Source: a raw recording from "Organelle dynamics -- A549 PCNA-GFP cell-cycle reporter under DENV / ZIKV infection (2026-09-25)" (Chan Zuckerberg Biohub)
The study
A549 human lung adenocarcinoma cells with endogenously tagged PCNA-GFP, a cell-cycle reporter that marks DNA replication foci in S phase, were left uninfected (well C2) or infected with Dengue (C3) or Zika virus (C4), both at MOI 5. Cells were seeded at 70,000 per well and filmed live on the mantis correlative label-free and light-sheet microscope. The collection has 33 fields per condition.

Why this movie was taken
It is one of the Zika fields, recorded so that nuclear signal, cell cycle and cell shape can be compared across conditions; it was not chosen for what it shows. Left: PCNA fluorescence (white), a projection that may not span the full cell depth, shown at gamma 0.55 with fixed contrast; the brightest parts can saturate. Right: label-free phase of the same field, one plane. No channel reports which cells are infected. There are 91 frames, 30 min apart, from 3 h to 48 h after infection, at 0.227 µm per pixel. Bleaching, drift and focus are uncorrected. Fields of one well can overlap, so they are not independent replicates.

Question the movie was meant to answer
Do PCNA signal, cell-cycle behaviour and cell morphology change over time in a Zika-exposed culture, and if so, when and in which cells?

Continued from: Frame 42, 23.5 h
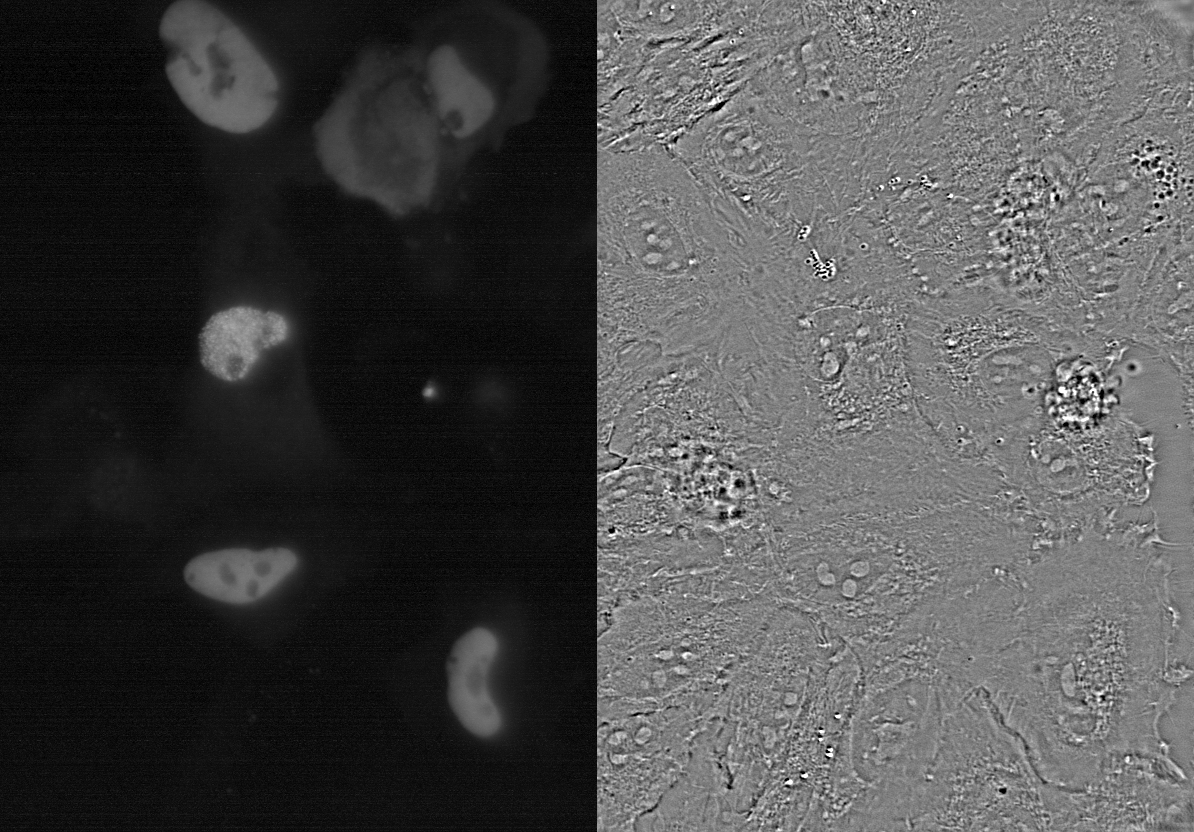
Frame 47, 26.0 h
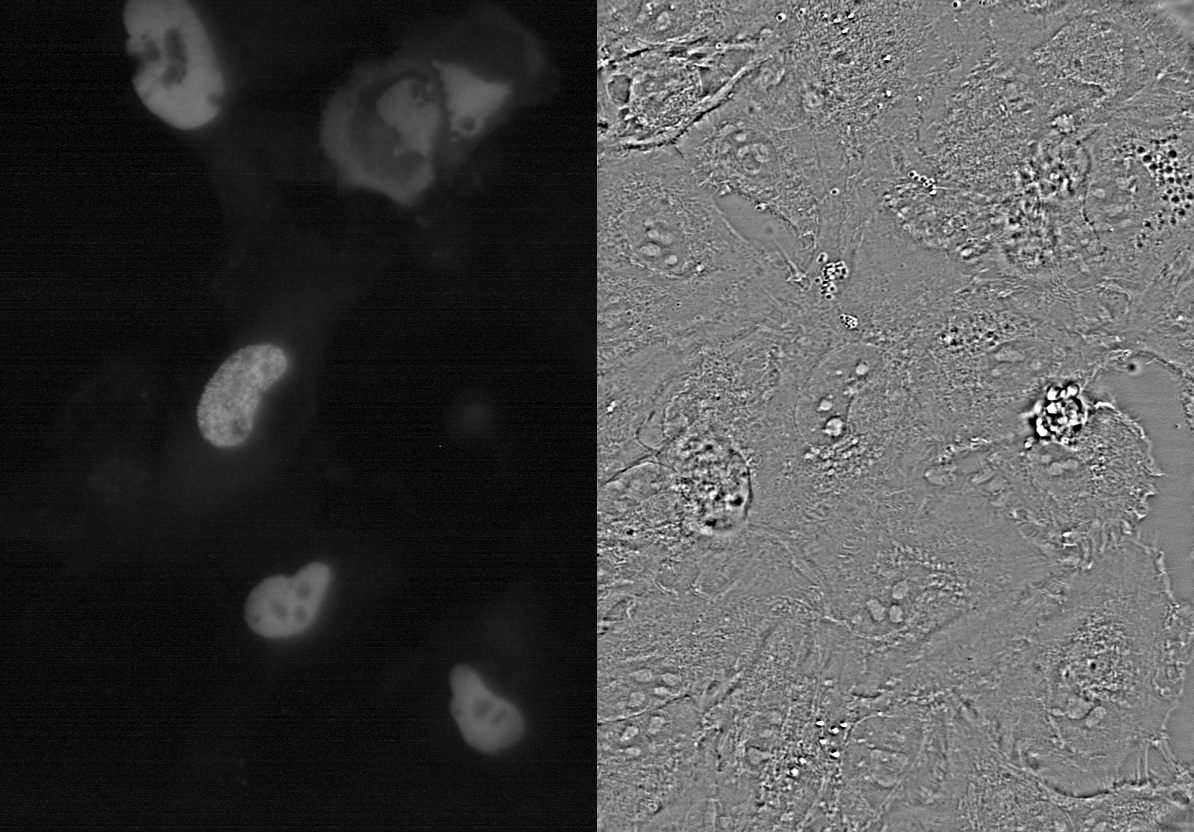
The post-mitotic cell near the top that lost its PCNA compartment is recovering it. PCNA stays spread through the cell at 24 h, a faint nuclear patch returns by 24.5 h, and by 26 h a lobed nucleus is clearly brighter than the cytoplasm, though haze remains. Reversal after about 2.5 h fits a ruptured envelope that has been resealed, followed by gradual re-import. In other cancer cells BAF and ESCRT-III carry out such repair. This weakens my suggestion of lasting pore damage by a viral protease.

The central cell keeps replicating about 5.5 h after S-phase entry, its many foci becoming slightly coarser, without clear late-S clusters. Its nucleus unfolds from a tight kidney into a longer bean, so the indentation is partly reversible.

The two lower nuclei stay smooth, with no sign of S phase. One shortens and gains a notch while the crescent becomes teardrop-shaped, consistent with passive reshaping. Another cell at upper right has more dark droplets, whose identity remains open.

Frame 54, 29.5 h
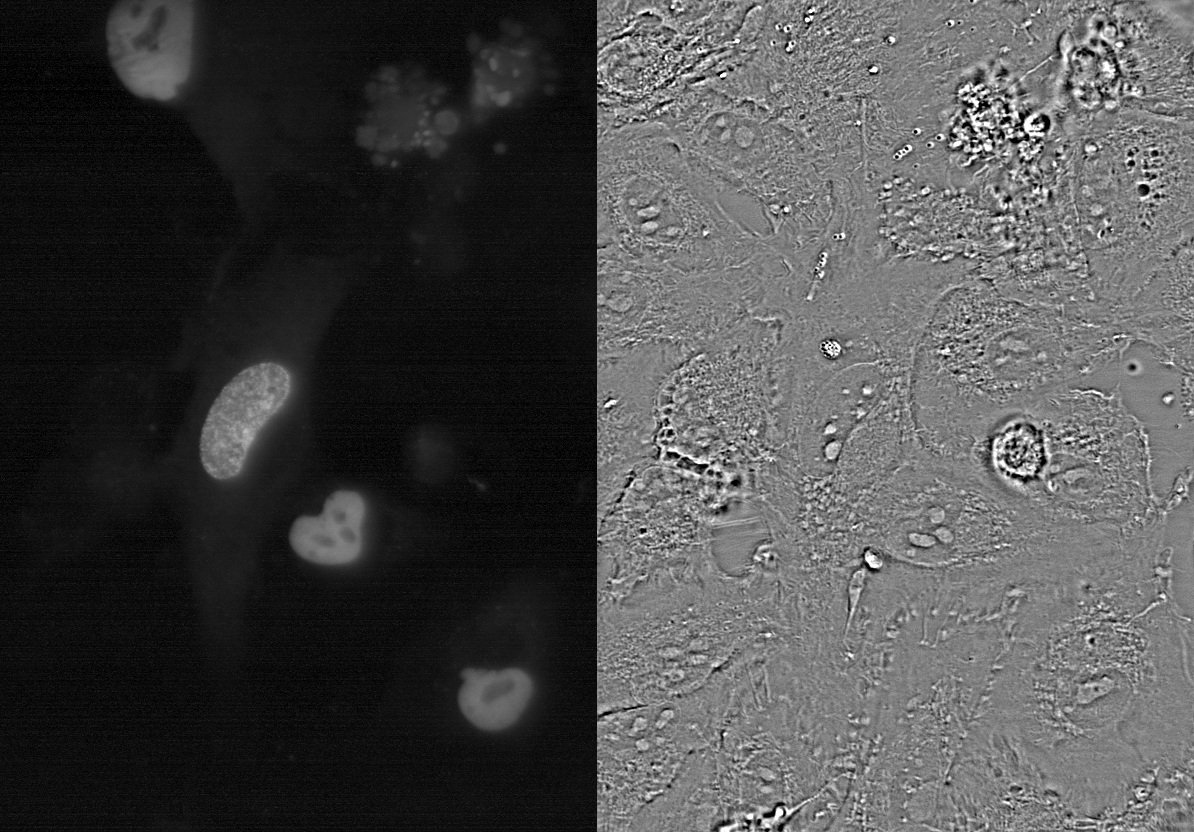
Both post-mitotic cells near the top die, apparently by apoptosis. The cell that had kept its PCNA nuclear has collapsed by 27.5 h and is a blebbed cluster by 28 h. Its neighbour, which had regained a nuclear compartment, stays spread through 28.5 h and collapses by 29 h, so its recovery at 26 h did not secure survival. PCNA ends up in dim bodies and scattered puncta, which are fragments rather than replication foci. The non-ruptured cell dying first argues against rupture as the sole cause. If these are the 15.5 h sisters, inherited mitotic damage or shared infection could explain such close deaths. Another cell, near the bottom, collapses by 26.5 h.

The central cell is still replicating about 9 h after S-phase entry, and its nucleus has grown from about 260 to 335 µm². Its foci are brighter and patchier, with some along the rim, suggesting mid S.

The two lower nuclei remain smooth, without S-phase foci. In the lower-right one, the drawn-out tip shortens and two nucleoli appear to fuse. The large top-edge nucleus also stays smooth, with no sign of mitosis.

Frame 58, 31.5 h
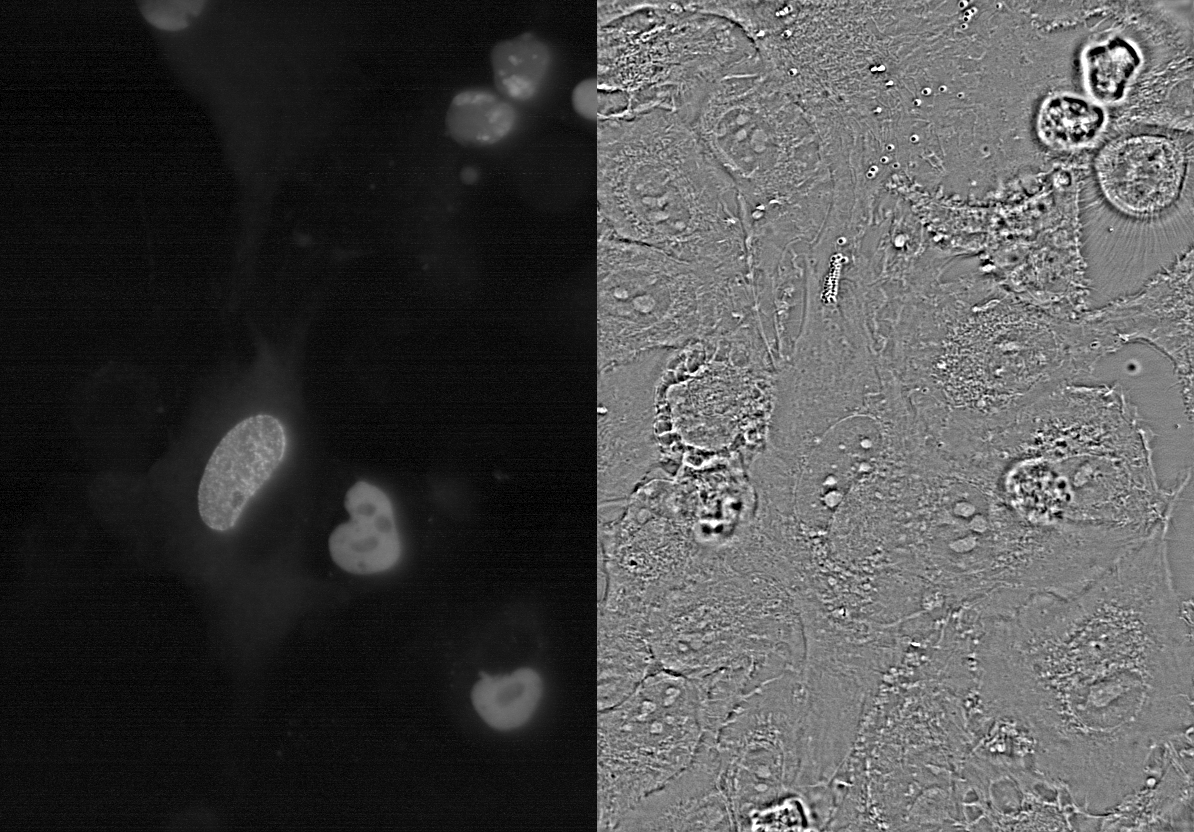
The central cell is still in S phase, about 11 h after entry. PCNA now outlines more of the nuclear rim and interior, in places as short linear arrays, fitting mid-S replication of peripheral heterochromatin; the coarse late-S clusters have not formed. Uninfected nuclei in this experiment needed about 11–15 h or more for the whole of S phase, so this duration alone gives no sign of slowed forks. The cell is also migrating, its nucleus advancing as the opposite process thins and withdraws.

The droplet-bearing cell at upper right is flat at 31 h but spherical by 31.5 h, with fine fibres radiating from its edge. These look like retraction fibres, so it is probably rounding for mitosis, though detachment before death is possible.

The two apoptotic cells' scattered blebs give way to two compact bodies holding bright PCNA patches, an advanced stage of death. At the left, a granular cell contracts inside a vesiculated rim, suggesting stress or early death. The two lower nuclei stay smooth, without S-phase foci, 20 h after their division.

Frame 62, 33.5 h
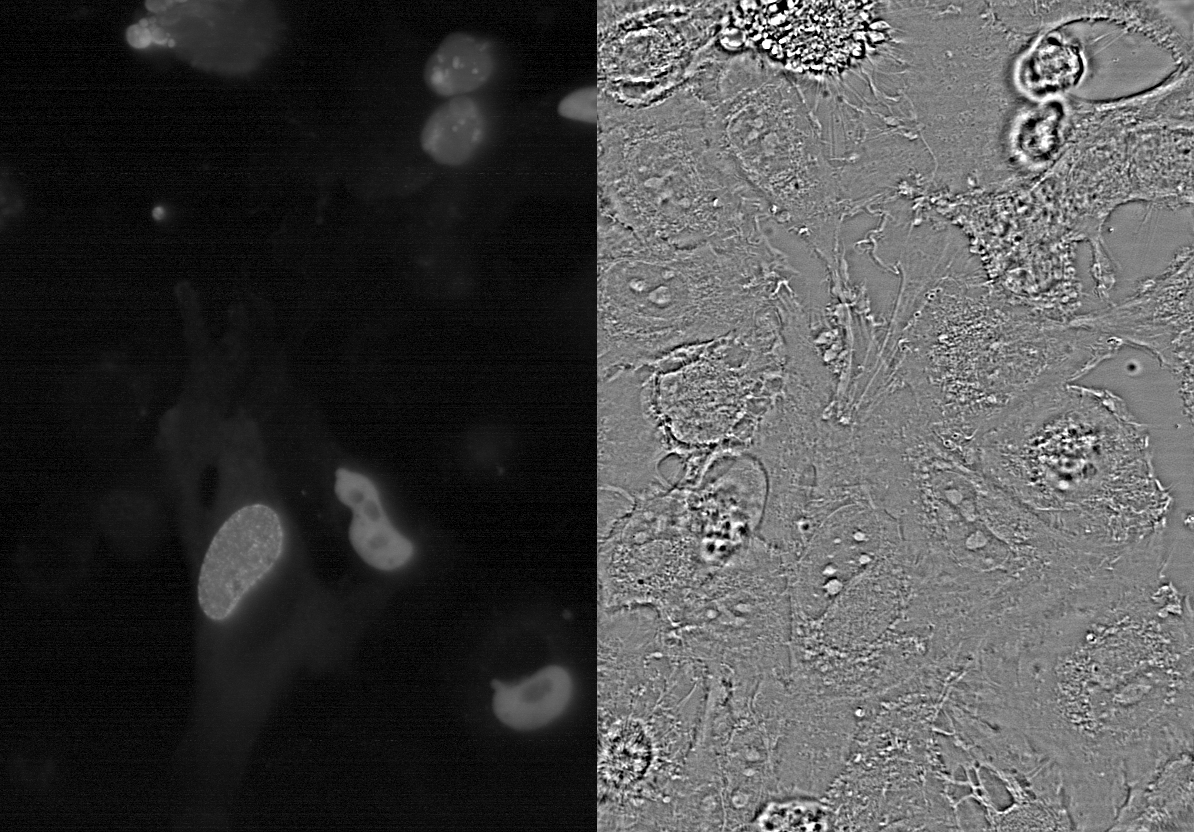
The top-edge cell that finished S phase at 13 h dies without dividing. Its large nucleus was smooth at every frame until 32.5 h, so it had spent about 20 h in an apparent G2, against 2.5–6.5 h in uninfected cells of this experiment. By 33 h it has pulled in its long process, leaving retraction fibres behind a blebbed body, and its PCNA goes from a compact nucleus to bright fragments beside a diffuse haze. This fits apoptosis with nuclear breakdown after a G2 hold. Unrepaired DNA damage, with or without Zika, could explain both, but nothing here reports it.

The rounded droplet-bearing cell stays spherical through 32 h, and by 32.5 h it is two blebbing halves parted by a cleft, which spread side by side by 33.5 h. It therefore divided, droplets and all. At lower left, an unlabelled cell rounds on retraction fibres by 32 h and has not produced clear daughters by 33.5 h. Smooth, clear swellings beside older dying bodies suggest membrane ballooning, probably secondary lysis.

The central cell is still replicating about 13 h after S-phase entry. Its linear arrays give way to discrete, dimmer puncta and rim foci, without late-S clusters. The nucleus beside it stretches and narrows at the waist but stays smooth, consistent with squeezing during migration rather than replication.

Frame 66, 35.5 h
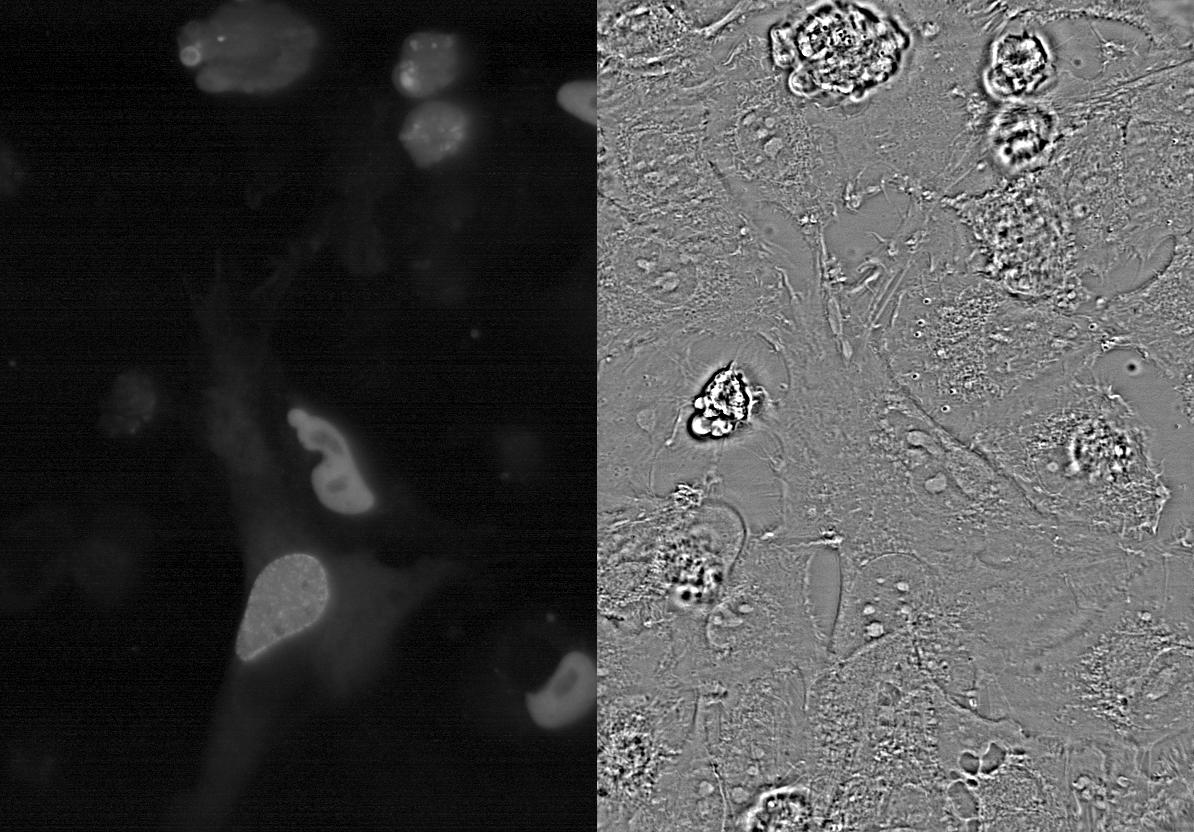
Another cell completes the path from stress to death. The granular cell at the left, which was contracting at 31.5 h, swells large clear vesicles along its edge at 34 h and by 34.5 h has collapsed into a blebbed cluster that then compacts. Only dim, mottled PCNA remains there. This supports my early-death reading and resembles apoptosis, but infection status is still unknown. The dying cell at the top consolidates into larger blebs around diffuse PCNA, and the swelling beside the older dying pair loses its outline by 35.5 h, probably by rupture or collapse.

The central cell is still in S phase about 15 h after entry, near the upper end of what uninfected cells here need. Its foci hug the nuclear rim, most strongly along one straightened side, but they are weakening instead of gathering into the coarse, bright clusters with which uninfected nuclei ended S phase. Late replication may be proceeding with few loaded clamps, or stalling. The cell keeps moving, spreading a broad lamella as its nucleus becomes teardrop-shaped.

The neighbouring non-replicating nucleus deepens its notch and pushes out a small knob from 35 h. This could be a nuclear bleb at a weak lamina site, though PCNA stays confined, giving no sign of rupture.

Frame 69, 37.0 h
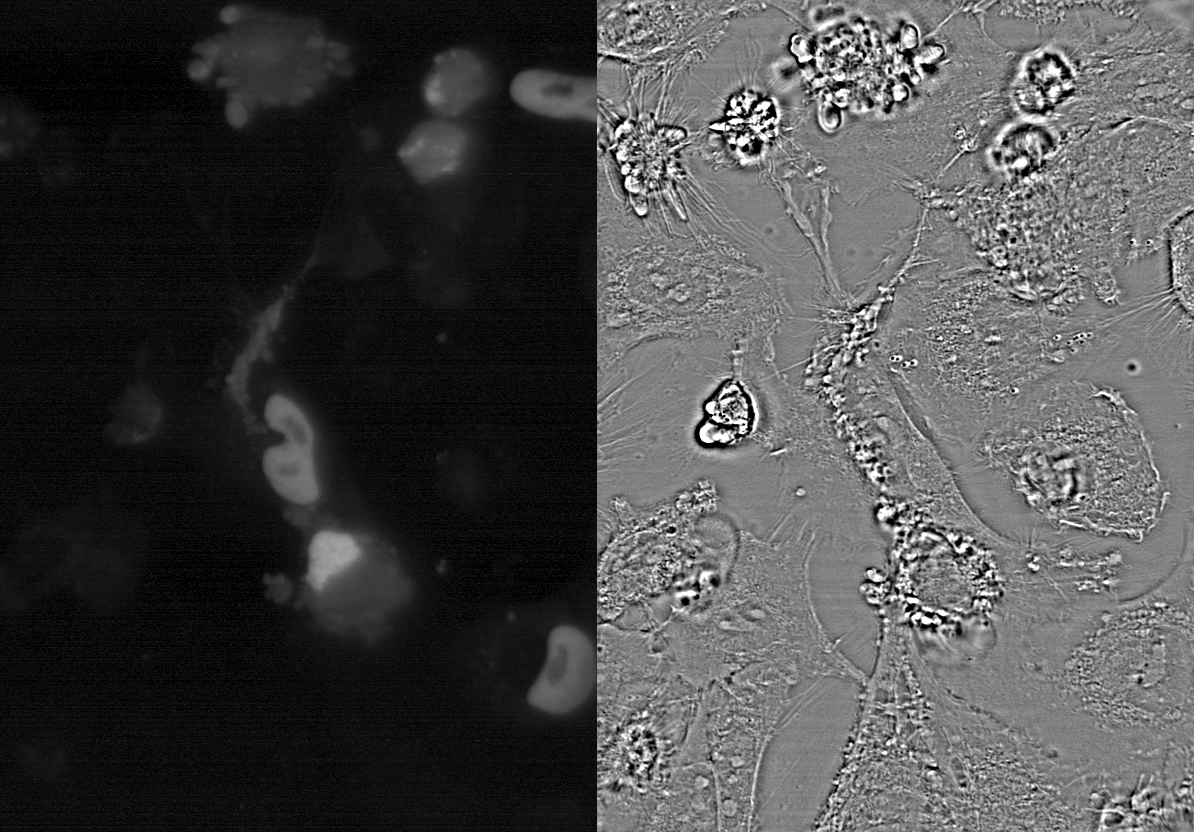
The central cell dies soon after its replication foci vanish. By 36 h they are gone, leaving smooth signal with dark nucleoli and a faint rim, though no coarse late-S clusters were seen. It may have finished replicating between frames, or stressed forks may have shed their clamps; neighbouring nuclei stay crisp, so focus alone is an unlikely cause. Its upper process narrows by 36.5 h, and by 37 h the cell has collapsed, with a beaded process, blebs and a shrunken nucleus packed with bright PCNA. This fits apoptosis with nuclear condensation. Its 15 h in S phase was within the uninfected range, so any link to replication stress or Zika remains a guess.

Two unlabelled cells near the upper left also become blebbed clusters on retraction fibres, one by 36.5 h and the next by 37 h, so death is clustering in time. The top dying cell extends larger blebs.

The adjacent nucleus stays smooth and reabsorbs its knob into a rounded lobe, so my lamina-bleb suggestion now looks weaker than reversible bending.

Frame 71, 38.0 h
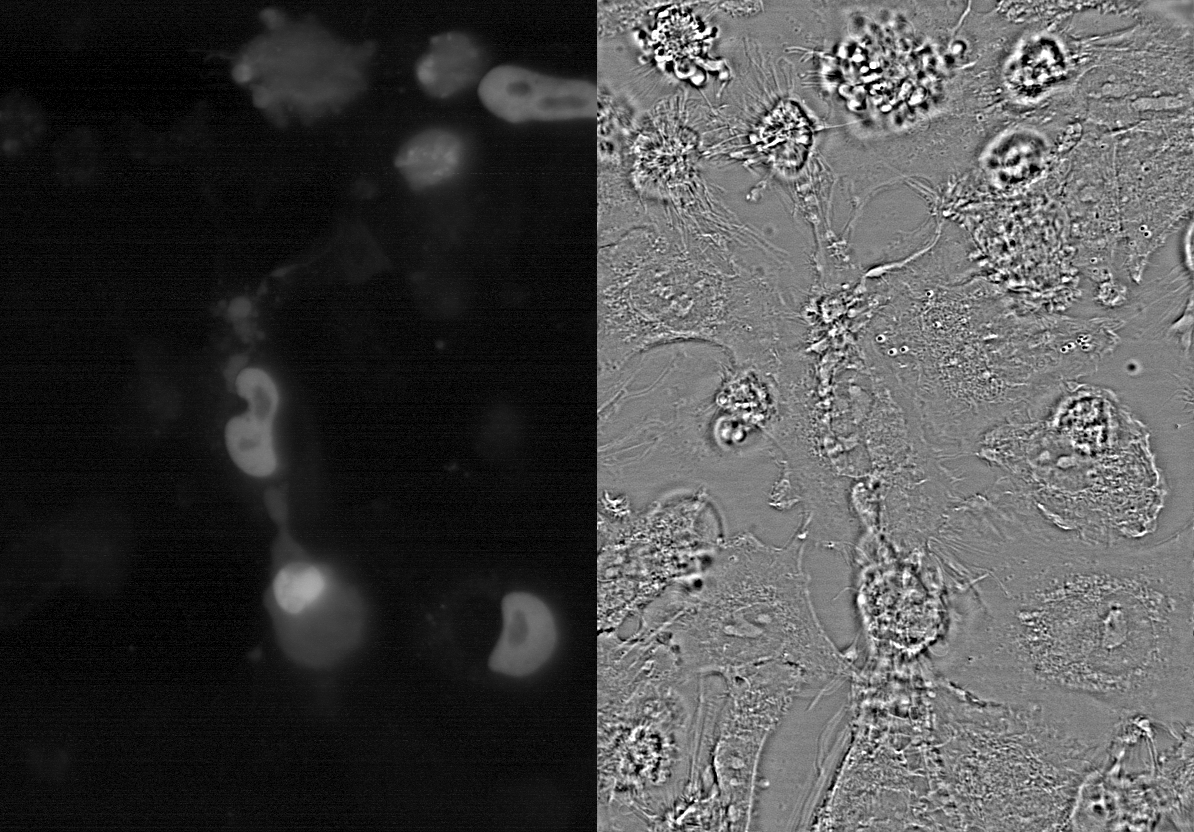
The central cell moves from active blebbing into a quieter stage of death. By 38 h its peripheral blebs are mostly gone and its body is a smooth sphere, with the shrunken nucleus pushed to one side as a compact, smoother-edged cap. PCNA stays concentrated in that cap, probably trapped in condensed chromatin, while dimmer PCNA fills the cytoplasm to a sharp boundary. The plasma membrane therefore seems largely intact. Its beaded process breaks up, leaving dim PCNA-containing fragments beyond the notched nucleus.

The compact body at the left, dead since 34.5 h, seems to go further: between 37.5 and 38 h it loses its sharp refractile outline, turns granular, and its weak PCNA fades almost to background. That fits membrane rupture and leakage, as in secondary necrosis.

Another cell near the upper left is a blebbed cluster by 38 h, adding to the recent deaths. The surviving labelled nuclei, including the notched and crescent-shaped ones, keep smooth, confined PCNA, so none is visibly replicating.

